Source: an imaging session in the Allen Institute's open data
# In a quiet mouse, visual cortex marks an odd grating most clearly after it has gone

A bold moving pattern that fills the screen ought to excite visual cortex. In this mouse, which sat almost motionless for 73 minutes, it lowered the average activity of primary visual cortex. A third of the recorded neurons were more active on a blank screen. When the pattern vanished, activity dipped again, and 0.3 s later it rebounded, with a burst in a small group of mostly upper-layer cells.

That late sequence carried the session's clearest sign of surprise. When the pattern just seen had broken a run of repeats, the dip was deeper and the burst about 40% larger. The much more conspicuous activity that followed a missing pattern was, for the most part, suppressed cells recovering.

## The circuit and the experiment

Primary visual cortex (V1) receives the eye's signals through the thalamus and exchanges connections with its neighbour, the lateromedial area (LM). Predictive theories propose that such circuits discount expected input and amplify unexpected input. The simpler rival is adaptation: cells that are stimulated often respond less, so anything rare looks large by comparison.

The recording, from the Allen Institute's OpenScope project, followed 2,055 cell bodies in a four-month-old male mouse, 1,127 in V1 and 928 in LM. Each area was imaged 9.5 times a second at four depths, from about 60 to 380 µm. The calcium indicator, jGCaMP8s, was targeted to cell bodies and expressed in excitatory and inhibitory neurons alike, so the two cannot be told apart. Activity is given as ΔF/F, the percentage by which fluorescence exceeds a cell's baseline. The mouse had no task and moved its wheel only 4% of the time.

Drifting stripes, or gratings, appeared for 0.37 s with blank gaps of 0.33 s. For about 27 minutes one grating, the standard, was shown 2,134 times. Four kinds of deviant interrupted it, 35 times each: a grating rotated by 45°, one rotated by 90°, a stationary grating, and an omission. Before and after this block came the same random mix of 14 directions, stationary gratings and blanks. In the mix each grating is uncommon but breaks no pattern, which makes it the best available comparison for a deviant. Later the mouse saw back-to-back gratings, standards at irregular intervals, prerecorded visual flow, a film of moving stripe-like texture shown twice, and small patches for mapping receptive fields.

All measurements below come from this one session. Other work and guesses are marked as such.

## 1. Gratings suppress nearly as many cells as they drive

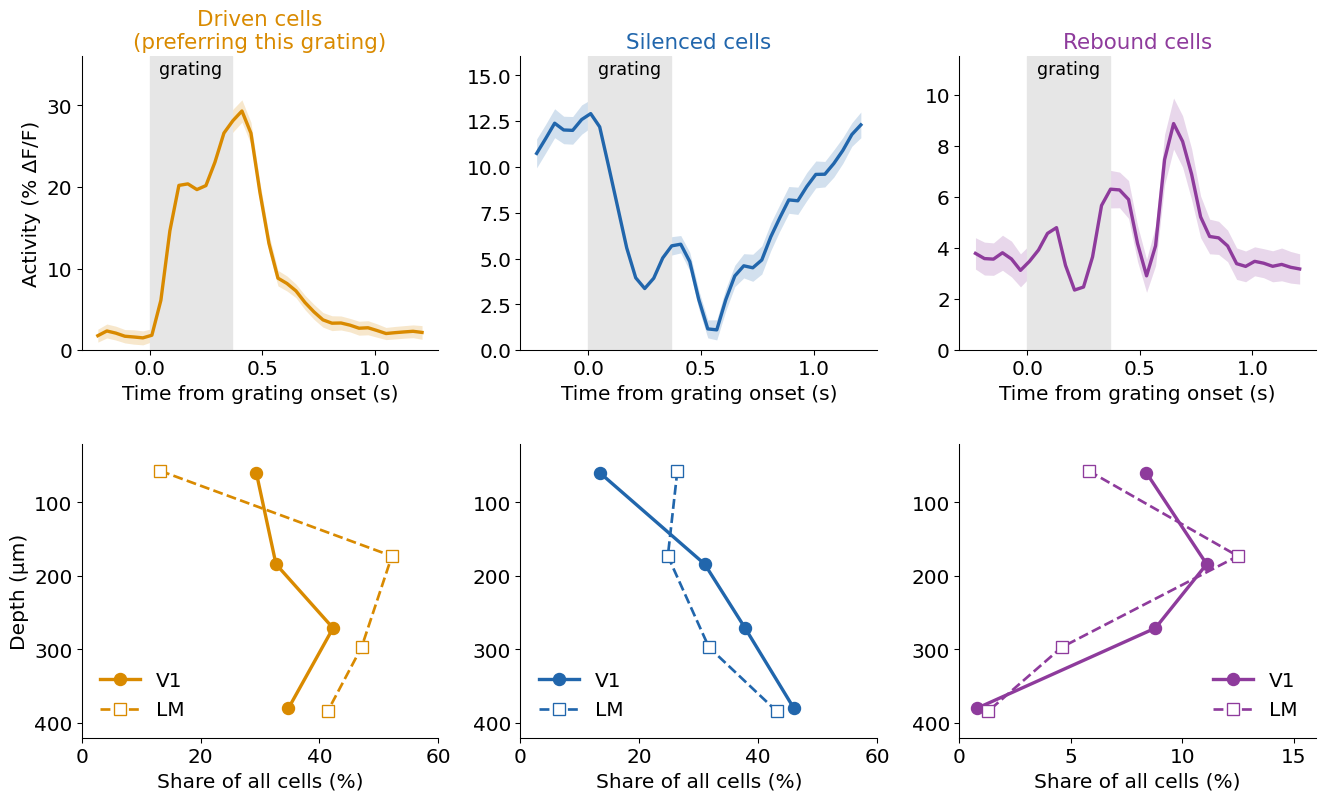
*Top: three groups of cells around an isolated grating, on trials not used to define them. Bands in all figures are standard errors across trials. Bottom: each group's share of the cells at each depth.*

In the random mix, 39% of cells were driven above their blank-screen level by at least one direction. Another group, 684 cells or 33%, were reliably less active during gratings than during blanks. I call these silenced cells, although their firing need not stop. Only 29 cells belonged to both groups. The suppression was broad: 71% of silenced cells fell below their blank level for all 14 directions.

The same cells behaved this way on other trials. An isolated grating took them from 12.5% to 5.3% ΔF/F. In V1 they outweighed the driven cells, and the mean of the whole population fell from 8.0% to 5.7%. In LM the two influences nearly cancelled, 7.0% against 6.7%. Motion mattered: a stationary grating suppressed silenced cells only about 60% as much as the same grating drifting, and did not lower V1's mean fluorescence.

Silenced cells became more common with depth, from 20% of cells near 60 µm to 45% near 380 µm, although weak signals in the shallowest planes may exaggerate this gradient. Stray light from surrounding tissue explains little of the effect, since 28% of cells still qualified when that light was subtracted in full.

Other work has traditionally put cells suppressed by contrast at 1–5% of visual neurons, and has identified VIP interneurons as a major source of them in V1 (eLife 2020, PMC7591255). A third of all cells is too many for that small class, so most silenced cells here are probably excitatory. The likely mechanism is that a large, high-contrast moving pattern recruits inhibition widely, and only cells well matched to it receive enough excitation to escape.

## 2. Silenced cells see well, and almost no cell responds to nothing

Judged by full-screen gratings, about six cells in ten would have been called unresponsive or suppressed. Yet 97% of all cells repeated their activity between the two showings of the film more closely than chance allows. So did 98% of the silenced cells. Their film responses were their own: with the signal shared across each plane removed, their median correlation between showings was 0.33, close to the 0.38 of grating-driven cells.

Small patches also reached them. A 20° patch revealed a clear receptive field in 35% of silenced cells, the same share as in the whole population, and in nearly all of these the best location raised activity.

Only about 1–2% of cells, depending on the criterion, showed no response to mixed gratings, patches or film. That share reached at most 3% with the stricter removal of stray light. Most lay in the shallowest planes, where signals were weak. Neurons that never fired may have been missed altogether.

Excitation by a patch and suppression by a full screen suggest surround suppression, in which stimulation beyond a cell's receptive field inhibits it. Somatostatin interneurons are a plausible source. This remains an inference, because the patches also had finer, faster stripes than the large gratings.

## 3. The circuit pauses, then rebounds 0.3 s after a grating disappears

The end of a grating did not release the circuit at once. Activity first fell to a trough about 0.2 s after the screen went blank. Then 150 cells, 7% of the total, rose sharply above both their level during the grating and their level on a prolonged blank. Just over half of these rebound cells were also driven by some grating direction. They made up 12% of cells near 180 µm, in layer 2/3, and only 1% near 380 µm, with a similar profile in both areas.

That gradient partly reflects the definition, which excludes cells that are very active on a blank. About 70% of all cells climbed out of the trough, as large a share near 380 µm as near 180 µm. Rebound cells are thus the most conspicuous part of an event that spans the imaged layers.

As a group they burst after every direction, reaching 9–14% ΔF/F, compared with 3% at the same moment after a blank. The group has soft edges: the same definition applied to the repetitive block picked out 124 cells, half of them the same ones.

The burst peaked just as the next grating was due, which makes it look like anticipation. Its timing, however, followed the end of the previous grating. It peaked 0.27–0.32 s after that moment whether the next grating came on schedule or much later, and also when the grating had been 0.1 s shorter. It was somewhat weaker in the irregular block.

V1 and LM burst together. Their burst sizes correlated at 0.68 from trial to trial, even with the mouse still and its pupil narrow, although the same cells covaried almost as closely during the grating. Other work describes visually evoked 3–5 Hz oscillations in mouse visual cortex (Einstein and colleagues, 2017) and links rhythms in that range to the thalamus (Nestvogel and McCormick, 2022). A pause followed by a burst at 0.3 s fits one cycle of such a rhythm. My guess is that the disappearance of the grating triggers a wave of inhibition in the loop between thalamus and cortex, and that these cells fire as it lifts. Imaging at this speed cannot confirm an oscillation.

## 4. A deviant deepens the pause and enlarges the burst

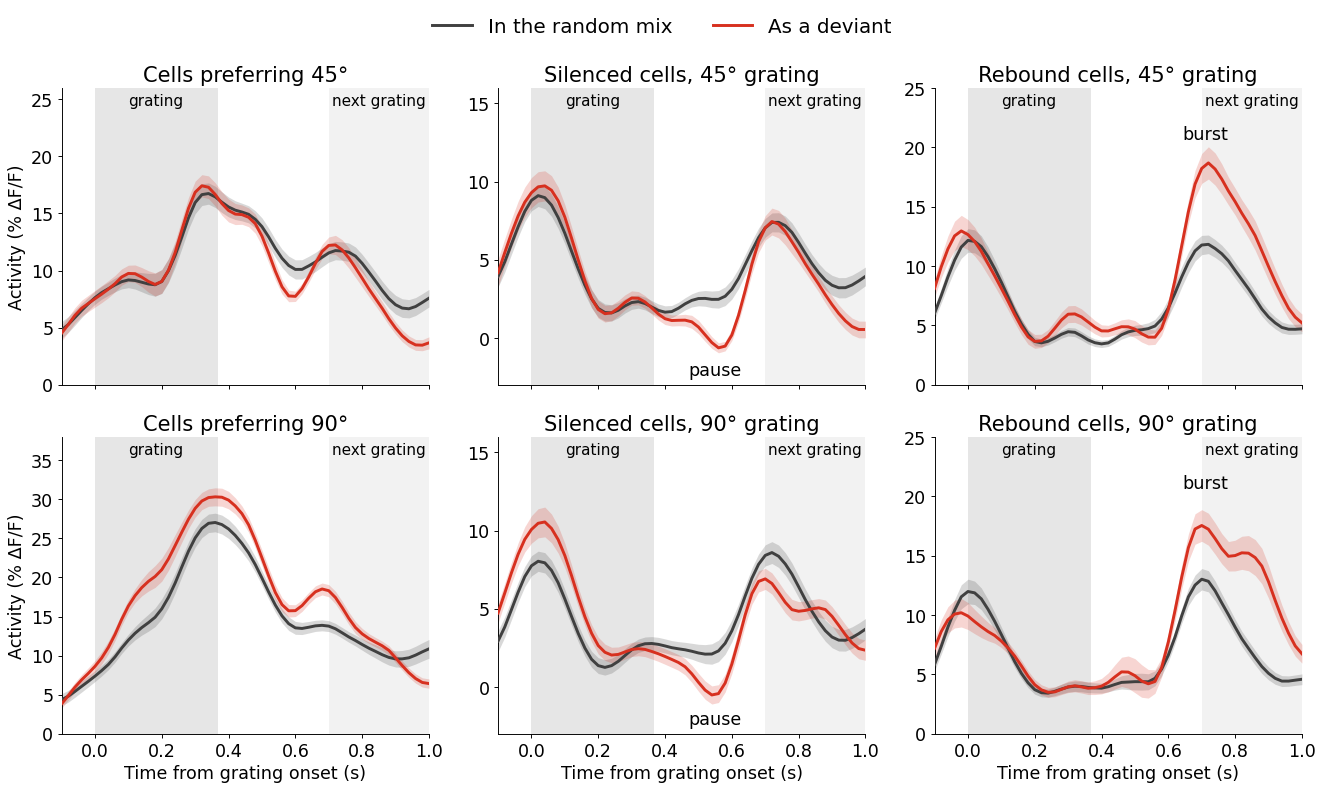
*The same grating shown as a deviant (red) or in the random mix (black). In the middle and right panels, the peak at time zero is left by the preceding grating.*

While a rotated deviant was on screen, the cells tuned to it responded only modestly more than they did in the random mix. The excess was 3% for the 45° grating, within noise, and 16% for the 90° grating. Measured from the level just before onset, the 90° excess was about 25%, while the 45° excess remained unreliable. The mean of all cells did not change reliably.

Rebound cells were little affected during the deviant, but afterwards their burst reached 15.4% ΔF/F, against 11.0% after the identical gratings in the mix. That is an increase of 40%, with a 95% confidence interval of 23–58%. It appeared for both rotations, at 43% and 37%, and in 77% of rebound cells. The other 1,905 cells, taken together, reached about the same level in both contexts, but after a deviant they climbed to it from a deeper pause. Silenced cells dipped to 0.0% ΔF/F, against 3.6% in the first mix and 1.5% in the second. Rebound cells themselves dipped no reliably lower.

Simple adaptation fits the larger burst poorly. The burst after the standard had not worn down, at 9.8% ΔF/F against 9.3% for the same grating in the mix. Rebound cells with no preference for either deviant showed the full increase. A change of orientation alone was also insufficient. Within the mix, the burst was about the same whether a grating had the same orientation as its predecessor or was at right angles to it, 11.6% against 12.3%. Each grating was four times rarer as a deviant than in the mix, but within the mix the burst did not grow when a direction had long been absent.

Slow drift is unlikely, because the mixes before and after gave 11.1% and 10.9%. The increase survived allowance for pupil size, movement, eye position and stray light. It also began before the next standard appeared: images taken wholly before that onset showed a 34% increase. It looked stronger in V1, at 58%, than in LM, at 18%, although in those early images the areas did not differ reliably.

The signal has limits. A stationary deviant raised the burst by only 19%, which was not reliable, and an omission produced no burst. Single trials overlapped widely, with a deviant's burst exceeding a control burst 70% of the time. Standard and deviant never swapped roles, and I noticed the effect while exploring the data, so it needs confirming in another animal.

Electrical recordings in other mice found adaptation early in layer 4 and deviance signals later, at 150–230 ms, in layer 2/3, together with increased 2–7 Hz activity (Gallimore, Ricci and Hamm, 2023 preprint, PMC10153128). The layer agrees, but the burst here comes about 0.7 s after the deviant began. One guess is that a deviant strengthens the whole cycle of inhibition and release. On ordinary trials, too, a deeper pause in the population preceded a larger burst, with a correlation of 0.4. That relation accounts for at most about 30% of the deviant effect, so a deviant may also leave the upper layers briefly more excitable.

## 5. The burst belongs to the quiet state

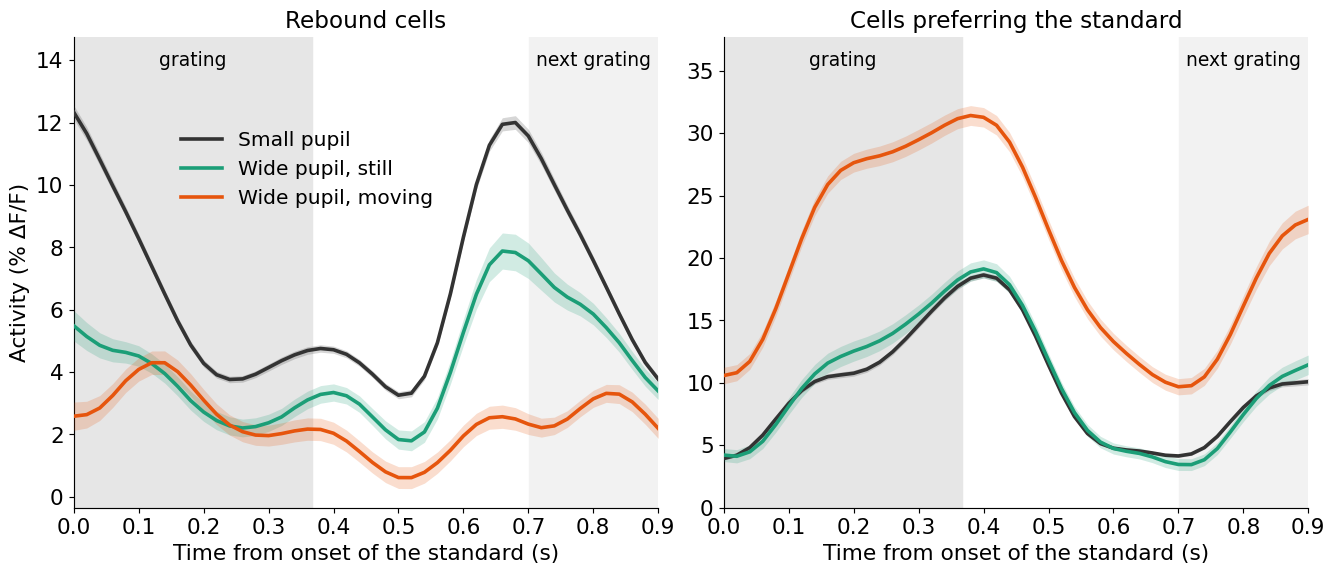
*Activity around the standard grating in three behavioural states.*

With the pupil narrower than its median, the burst after a standard averaged 10.7% ΔF/F. With the pupil at least a quarter wider than the median and the mouse still, it fell to 7.0%. When the mouse also moved the wheel it was nearly gone, at 2.4%.

Cells preferring the standard went the other way. Their activity during the grating was 14% ΔF/F with a narrow pupil, 15% with a wide pupil alone, and 28% during movement. Dilation alone therefore went with a weaker burst, while the direct response grew only when the animal moved. Opposite changes in intermingled cells are hard to attribute to motion of the brain. The wide-pupil trials were few, however: 172, from 18 bouts.

Arousal is known to depolarise thalamic and cortical neurons and to suppress slow, synchronised activity, and that probably removes the conditions for a rebound. It also means that a jolt of arousal is a poor explanation for the deviant effect, since arousal shrinks the burst. A mouse that ran throughout this protocol might show little of this signal.

## 6. The response to an omission is mostly recovery

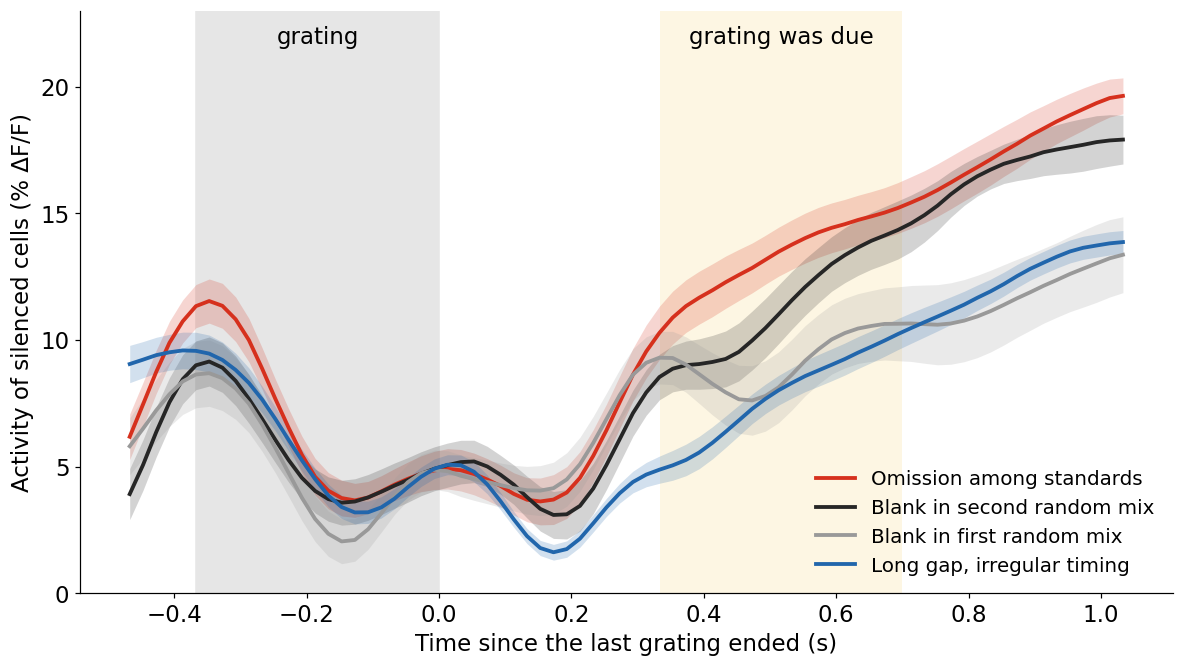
*Silenced cells during about a second of blank screen in four contexts. The cream band marks when a grating was due in the rhythmic blocks.*

When a standard was left out, 46% of all cells were more active than on standard trials. This could pass for a widespread error signal. But the silenced cells began climbing about 0.2 s after the previous grating ended, before anything could be known to be missing. They had gone from 4% to 10% ΔF/F by the time the grating was due, and continued to 19% with no new step upward.

Long gaps in the irregular block, where onsets were hard to predict, produced nearly the same further climb: 8.8 percentage points, against 9.2 during omissions. Blanks in the second random mix gave 9.7. Largely the same cells took part, with a correlation across cells of 0.82 between the effects of omissions and of irregular gaps. In the longest gaps, activity levelled off after about a second.

Two observations resist a purely fixed recovery. Blanks in the first mix produced a climb of only 4.1 points, so something changed over the session. And the earliest part of the recovery was twice as large among rhythmic standards as among irregular ones, even at matched pupil size, with activity ending about 6 points higher. Rhythm may speed the release from suppression, although the irregular block also came later and contained more blank time.

The main result agrees with spike recordings in other mice, in which visual cortical neurons ramped through an omitted image without interruption while some hippocampal cells responded at the expected time (Science Advances 2025, PMC12094227). Here the ramp probably reflects inhibition wearing off in cells that gratings normally hold down.

## 7. Earlier gratings leave short-lived marks

In the mix, one preceding grating had little effect across a 0.33 s gap. Tuned cells responded equally after similar and dissimilar orientations, once leftover fluorescence was discounted. With no gap, a similar predecessor reduced the added response by about 18%.

Long repetition did more. Cells preferring the standard responded about a third less in the repetitive block than in the mix, relative to blanks. The size depends on the baseline and the cells chosen, and inferred spiking suggests a loss nearer 60%. No deficit lasted. After more than two thousand repeats, the response to that grating in the second mix was 27% larger than in the first. This is not good evidence of learning the standard, because responses grew by 20% on average across all directions, and by 40% or more for some that were never the standard.

Deviants did not refresh the response to the standard. Rotated ones pushed standard-preferring cells below their blank level, and the cells were still low when the standard returned. Their activity on that trial was about a third below usual after a 45° deviant, about 10% below after a 90° deviant, which is within noise, and unchanged after an omission. Inferred spiking, which discounts leftover fluorescence, also fell by about 30% after the 45° deviant and not at all after the 90° one. The nearer orientation may leave lingering inhibition, or tire inputs that it shares with the standard.

## What this circuit seems to do

In this resting animal, each grating drove the cells that matched it and suppressed a third of the population. Its disappearance brought a widespread pause, a rebound that overshot most often in layer 2/3 of both areas, and a recovery lasting about a second. An omission mostly let that recovery run on, whereas a rotated grating deepened the pause and enlarged the burst. Whether other brain areas use the enlarged burst is unknown. Electrical recordings in thalamus and cortex, with gratings of varied duration, could show where it starts and whether this late deviance signal always waits for the stimulus to end.

